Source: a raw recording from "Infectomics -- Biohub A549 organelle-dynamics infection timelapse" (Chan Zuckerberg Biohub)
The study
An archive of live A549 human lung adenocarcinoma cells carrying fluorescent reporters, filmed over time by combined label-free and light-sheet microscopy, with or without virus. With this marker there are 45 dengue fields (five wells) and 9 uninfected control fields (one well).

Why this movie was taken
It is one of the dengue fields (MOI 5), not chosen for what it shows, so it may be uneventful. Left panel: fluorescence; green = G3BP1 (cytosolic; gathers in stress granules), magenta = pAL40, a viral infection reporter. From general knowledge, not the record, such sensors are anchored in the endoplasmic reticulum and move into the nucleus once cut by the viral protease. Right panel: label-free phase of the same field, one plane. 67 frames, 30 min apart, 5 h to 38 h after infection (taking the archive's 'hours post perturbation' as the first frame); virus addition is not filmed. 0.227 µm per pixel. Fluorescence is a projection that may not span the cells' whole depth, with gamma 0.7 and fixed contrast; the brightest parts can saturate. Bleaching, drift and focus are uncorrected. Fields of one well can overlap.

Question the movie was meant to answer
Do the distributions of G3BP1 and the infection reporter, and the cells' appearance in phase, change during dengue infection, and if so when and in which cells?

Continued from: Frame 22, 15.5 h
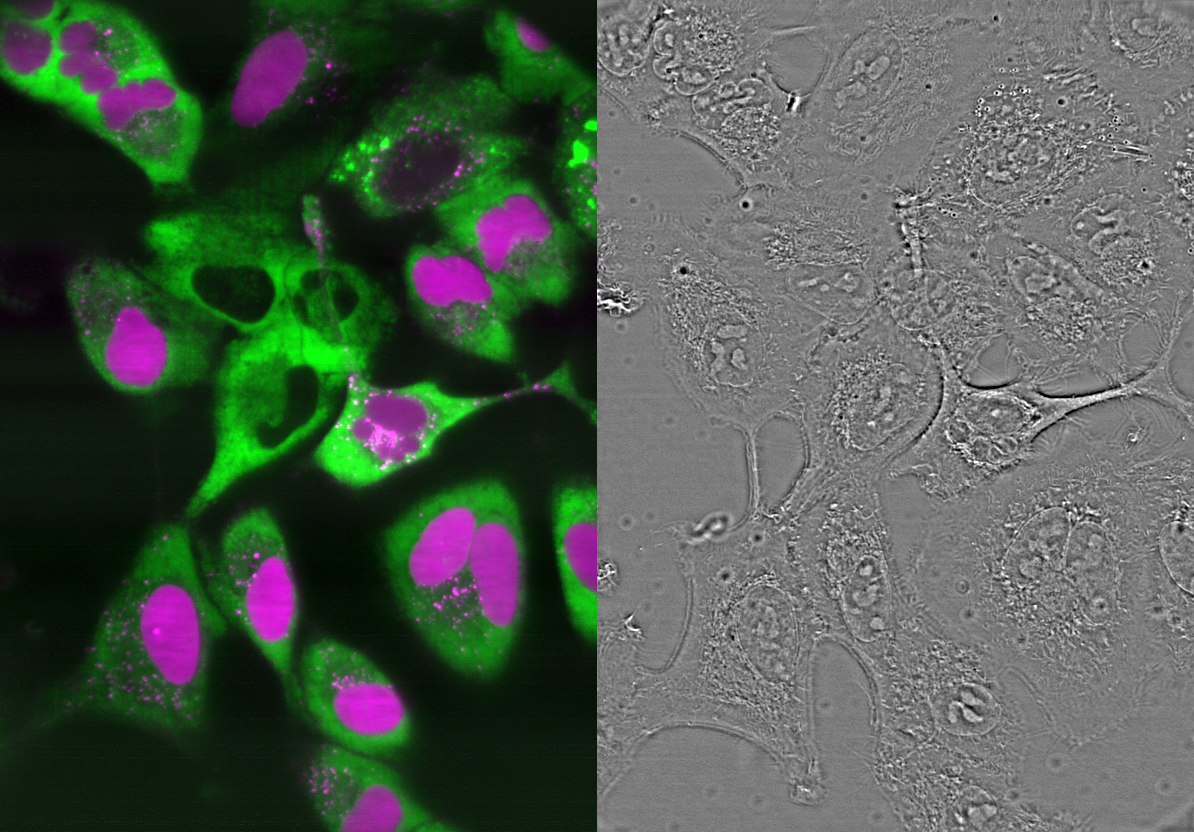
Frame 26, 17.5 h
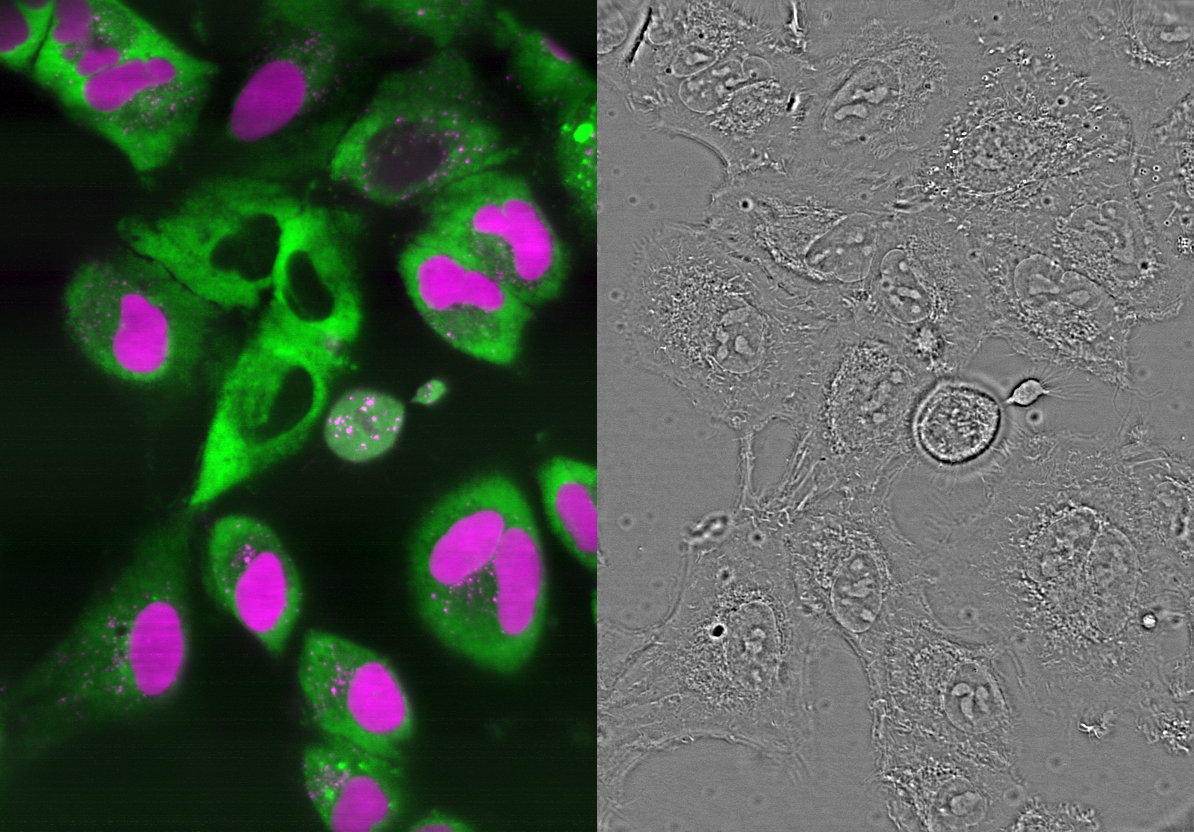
The first granule responder has now completed its recovery: its G3BP1 foci shrink through 16.5 h and are essentially gone by 17.5 h, about 11 h after onset, so stalled mRNA has probably been released. Its nucleus remains dim for the reporter. The second responder keeps its clumps. The lowest cell has gained small G3BP1 foci by 17.0 h despite a bright nuclear reporter, so the apparent split between the two signals is not absolute.

The compact cell's contraction now looks like mitotic entry. It rounds up between 16.5 and 17.0 h, its arm beads and draws back by 17.5 h to a small body lying close beside the cell, probably still attached, and reporter disperses from the main nucleus and small lobes together, as expected if their envelopes break down. Death is possible, but its smooth outline argues against it. The cell at the side edge probably divided, dispersing its reporter at 16.5 h and showing it nuclear again by 17.5 h.

The compact cell's other arm has withdrawn from over its reporter-poor neighbour, whose nucleus is single and intact.

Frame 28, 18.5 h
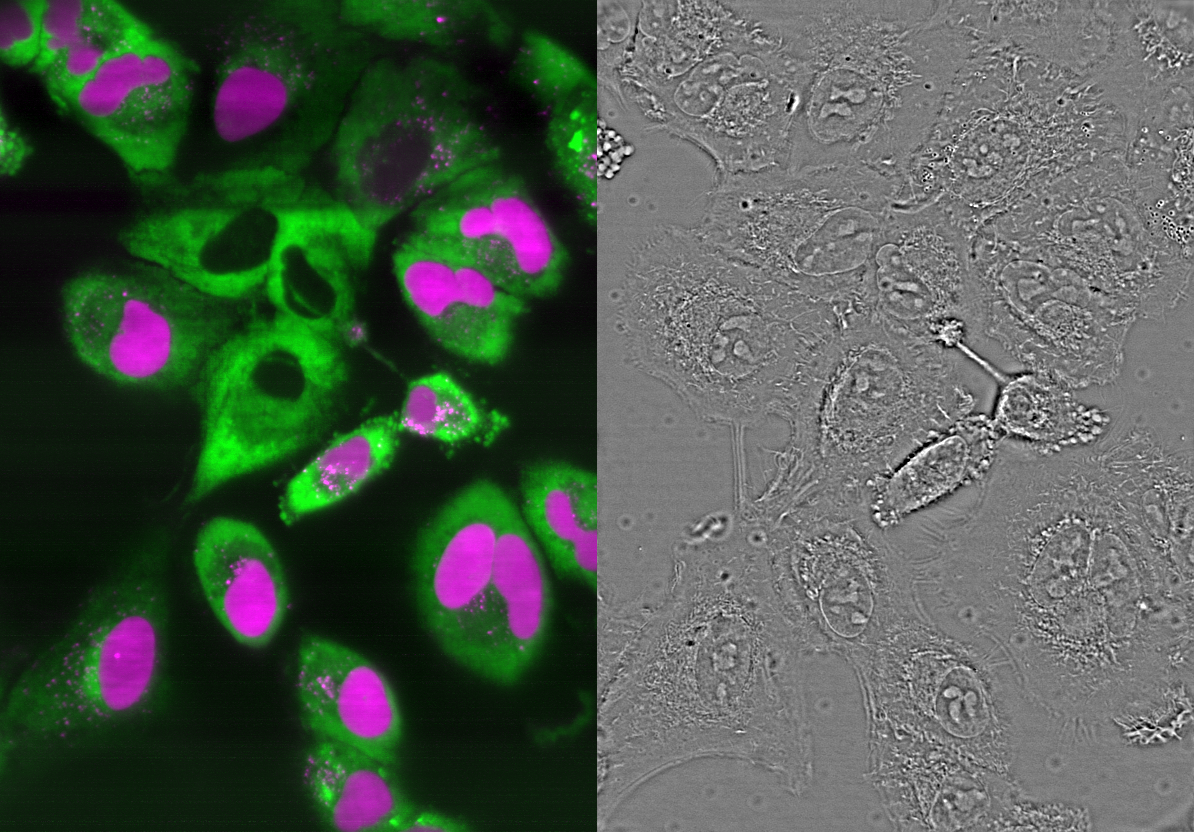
The rounded compact cell was indeed in mitosis: it splits into two daughter bodies between 17.5 and 18.0 h, which rules out death as the reason for its rounding. Both daughters bleb at 18.0 h, one vigorously. By 18.5 h they are elongating with small residual blebs, as expected when cortical contractility relaxes and adhesion returns. They still touch, so final separation is not established. Each now has a defined nucleus that excludes G3BP1 and holds moderate reporter, weaker than in many neighbours. This again fits import of a soluble pool after division, so it is not evidence of new cleavage. One daughter stays tethered by a taut thread to a small body beside the reporter-poor cell, probably an old adhesion remnant; this daughter also takes in the beaded arm left from before division.

The first granule responder stays free of granules with a dim nucleus, so its recovery is holding, while the second keeps bright clumps. A blebbing body at the opposite edge could be a dying or respreading cell.

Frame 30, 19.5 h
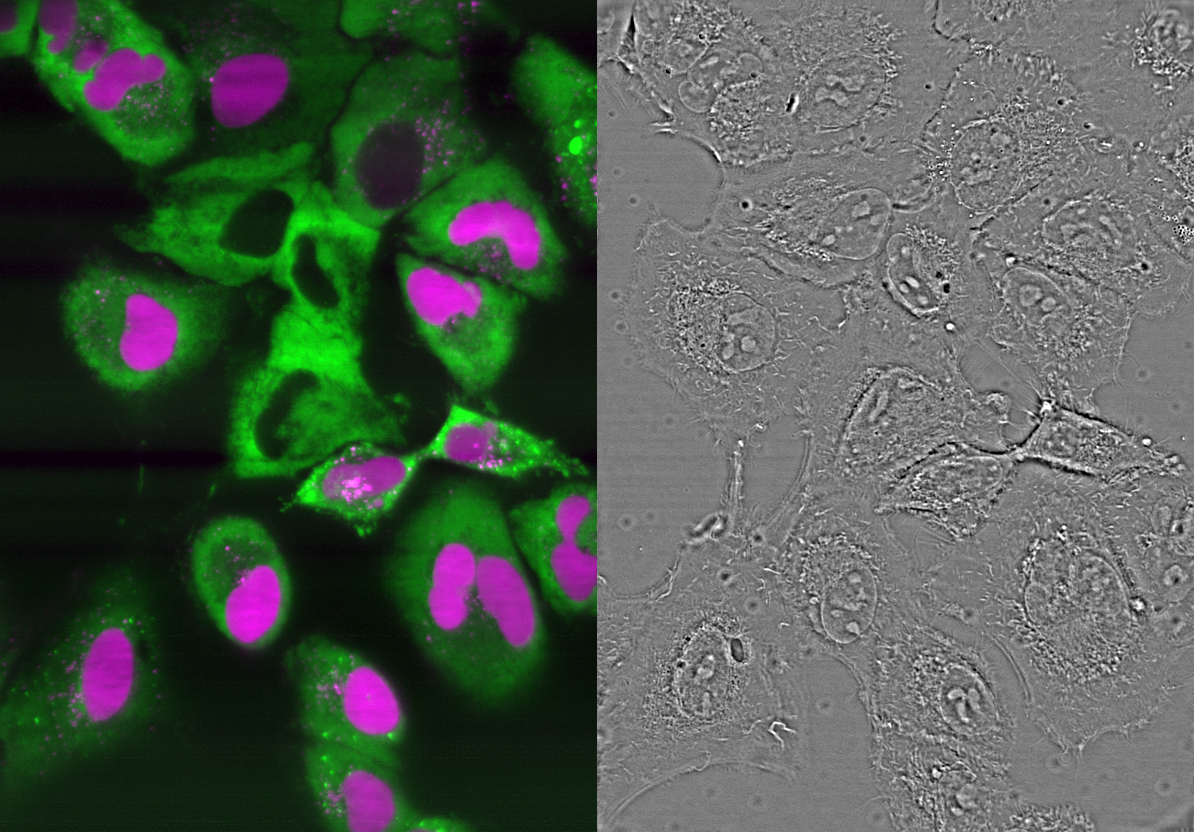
The recently divided compact cell's daughters are re-establishing adhesion, but not steadily. At 19.0 h both contract and bleb again, losing contact with each other; by 19.5 h they are stretched flat and joined by a thin arm. As the tethered body moves toward its daughter and reaches her margin, the old adhesion has probably released and been reeled in. Their nuclear reporter stays moderate. Small bright G3BP1 spots at 19.5 h could be granules or residual blebs.

The nearby reporter-poor cell repolarises: its long tail retracts by 19.5 h while its body extends toward the upper neighbour. Its nucleus becomes crescent-shaped, probably deformed by the cytoskeleton or perinuclear organelles.

The second granule responder's clumps now look like one rounded body, consistent with fusion, though the cell is partly out of view. Small foci are also appearing in the lowest cell's upper neighbour despite its bright nuclear reporter, but tentatively.

The blebbing body at the edge elongates at 19.0 h, then leaves view, favouring a living, motile cell over a dying one.

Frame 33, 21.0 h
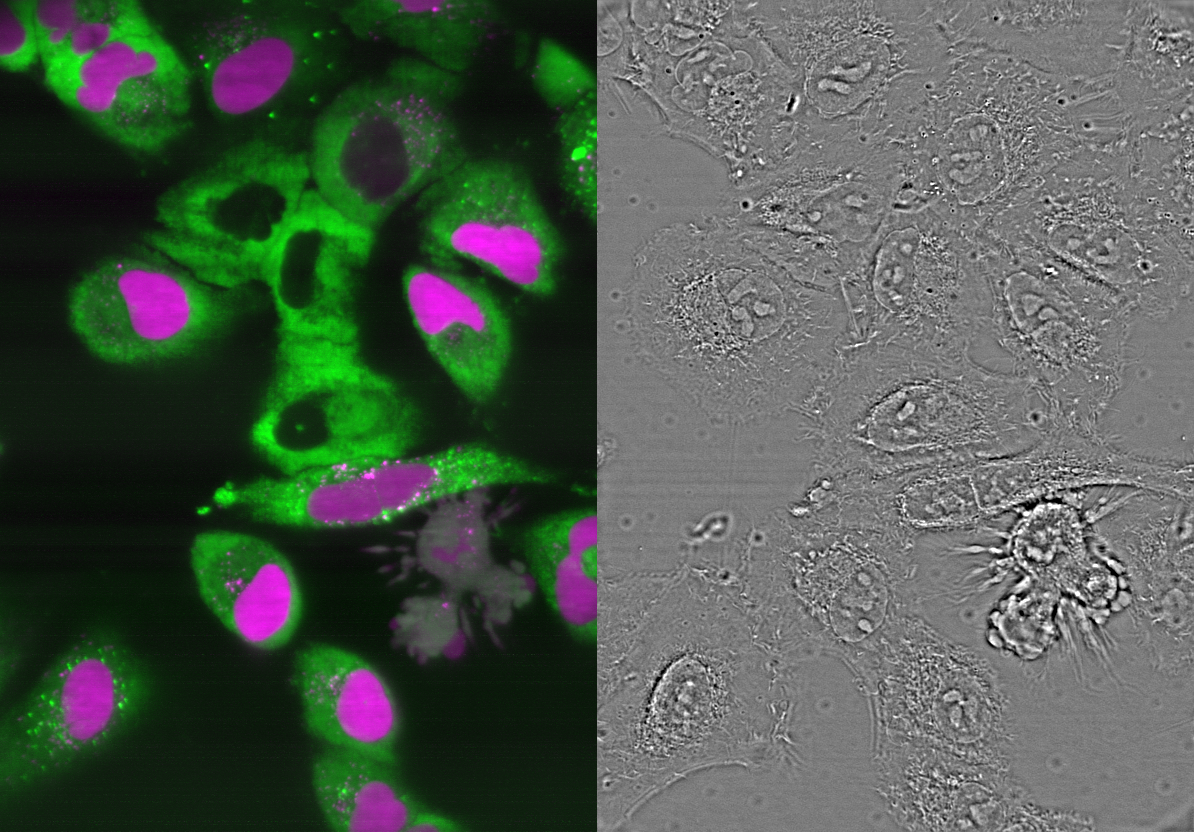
The compact cell's daughters have apparently become one binucleate cell, probably because an unsevered bridge let their cytokinesis regress. Their thin link at 19.5 h becomes broad shared cytoplasm by 20.0 h, and the two abutting nuclei stay within one outline through 21.0 h; close overlap is less likely, since no G3BP1 boundary remains.

The older binucleate cell probably enters mitosis. Reporter spreads from both nuclei into the cytosol by 20.0 h while it is still flat; by 20.5 h it is a smooth sphere on retraction fibres with reporter mixed throughout and a central bar in phase, as expected after envelope breakdown and chromosome congression. By 21.0 h it separates into about three blebbing lobes, fitting a multipolar division of a cell with two nuclei' worth of centrosomes. Apoptosis with leaking nuclei is less likely after that smooth sphere, but respreading daughters would decide.

The spindle-shaped cell, now low at the side edge, builds up many G3BP1 foci, clearly by 20.5–21.0 h. It was the first cell with clearly raised nuclear reporter, and it had stayed free of an obvious granule field for hours, so reporter-positive cells do not suppress granules uniformly or permanently.

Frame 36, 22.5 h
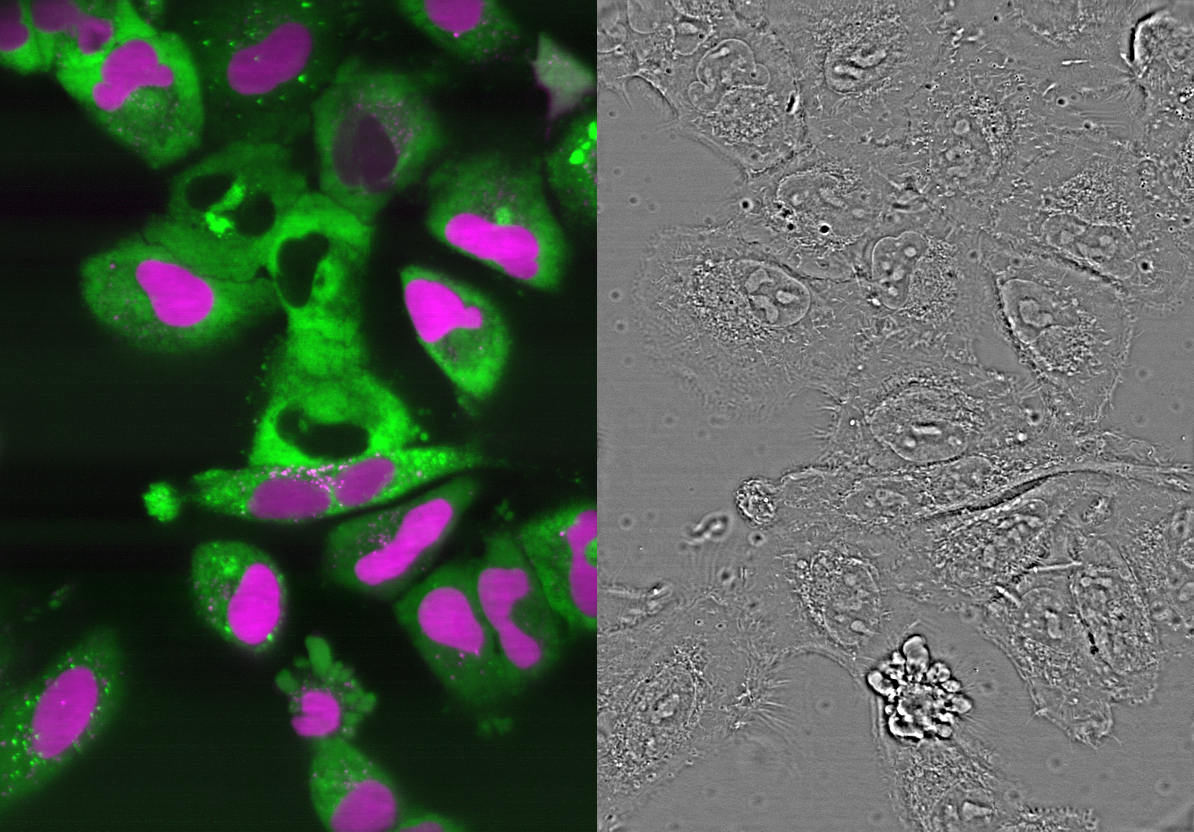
The old binucleate cell was in mitosis: between 21.0 and 21.5 h its blebbing lobes respread into three daughters, each with one nucleus refilled with reporter. Phase shows borders meeting between all three, so this was a tripolar division in which cytokinesis apparently succeeded. One nucleus is C-shaped and another elongated from the outset, as uneven chromosome segregation could produce.

One of the reporter-poor cells, a daughter of the division at 11.5–12 h, has launched a strong stress-granule response. Small G3BP1 foci at 21.5 h become large bodies against its nucleus by 22.5 h, while its diffuse G3BP1 dims, consistent with recruitment from the cytosol. Its abutting sister stays diffuse, so the trigger is again cell-specific; infection cannot be read here. Foci also build up in the reporter-bright cell below the fused binucleate cell, and a small cluster in one of the daughters below the first responder.

The lowest cell's upper neighbour collapses between 22.0 and 22.5 h into large G3BP1-filled blebs. It had carried small G3BP1 foci beforehand. Its reporter stays concentrated in a compact nucleus rather than dispersing as in mitosis, so apoptosis is likely, though earlier blebbing here proved reversible.

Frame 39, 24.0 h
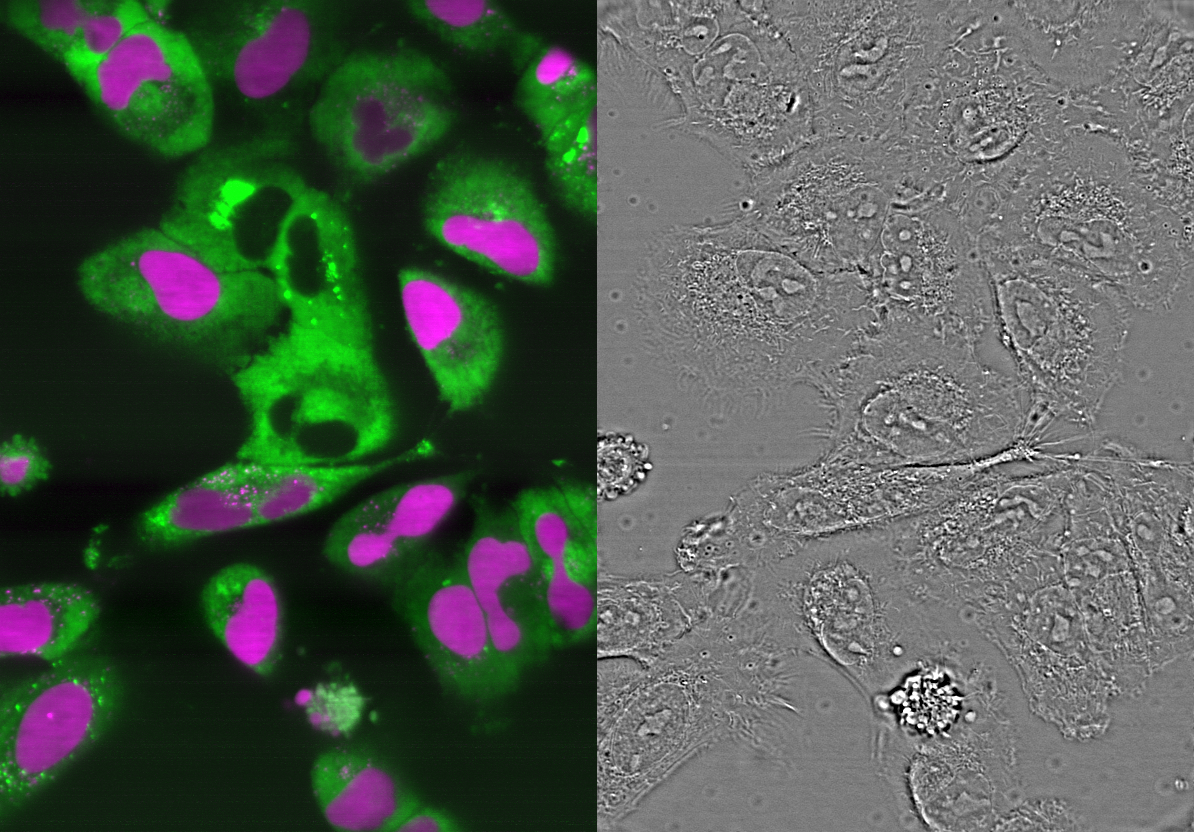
The collapsed cell is dying: its compact, reporter-bright nucleus breaks into several rounded bodies by 23.0 h, and the shrunken body never respreads through 24.0 h. Nuclear fragmentation without recovery fits apoptosis, which dengue may have triggered, though uninfected cells also die. A second blebbing, rounded cell comes into view at the side edge by 23.5 h, but its compact nucleus stays whole, so contraction or recent division is as likely as death.

The stress-granule response has reached the abutting reporter-poor sister, which gains G3BP1 foci at 23.0 h and more by 24.0 h. The trigger is therefore not strictly cell-specific: the two cells, born from one division at about 12 h, may share a state, or respond to a local signal. In the first of the pair, bodies coalesce into one large mass, while the reporter-poor cell below them stays mostly diffuse. Foci in the reporter-bright cell beneath the fused binucleate cell become less distinct, suggesting partial disassembly.

Several reporter-bright nuclei are dumbbell- or C-shaped. They include two of the three daughters of the tripolar division and the side-edge cell that probably divided at 16.5–17.5 h, so imperfect nuclear re-formation after mitosis is a better explanation than cytoskeletal pressure alone.

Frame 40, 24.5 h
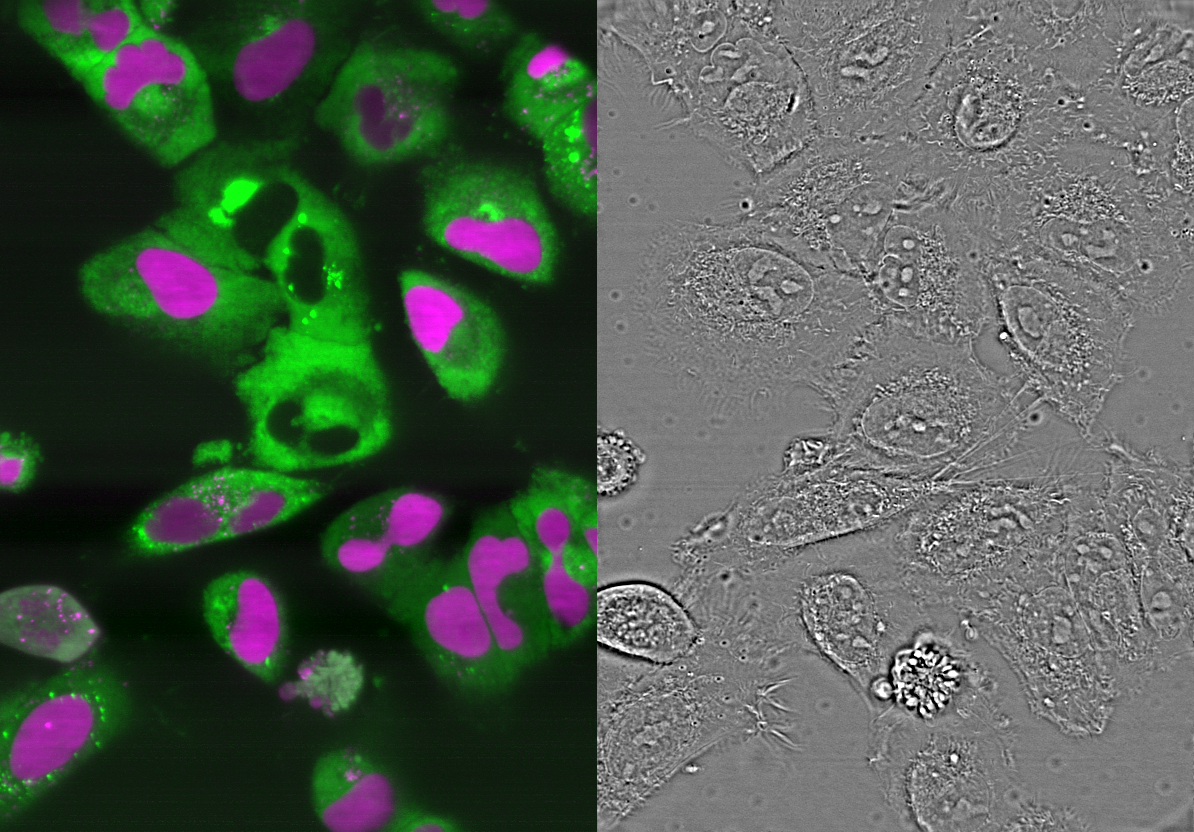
Even a reporter-bright cell can still enter mitosis at this stage. The cell at the side edge, above the spindle-shaped cell with its scattered G3BP1 foci, goes within 30 min from flat with a bright nucleus to rounded, with reporter diluted through the whole cell and its puncta scattered. Its smooth, refractile outline fits rounding after nuclear envelope breakdown, and the central zone poorer in G3BP1 may hold chromosomes. Early death with nuclear leakage is less likely without blebs or fragments, but daughters would settle it.

The apoptotic cell contrasts with this: it stays shrunken and blebbed, while its nuclear fragments lose reporter signal, probably through leakage or breakdown.

The fused binucleate cell withdraws its long thin process and shortens, keeping both moderately bright nuclei. A blebbing, G3BP1-filled lobe, of uncertain owner, now lies between it and the reporter-poor cell above.

The reporter-poor pair keeps its stress granules. The first cell's large mass stays irregular, a broad body with a smaller lobe pressed against the nucleus, while a G3BP1 spot in the notch of a reporter-bright nucleus nearby, present since about 22 h, persists.

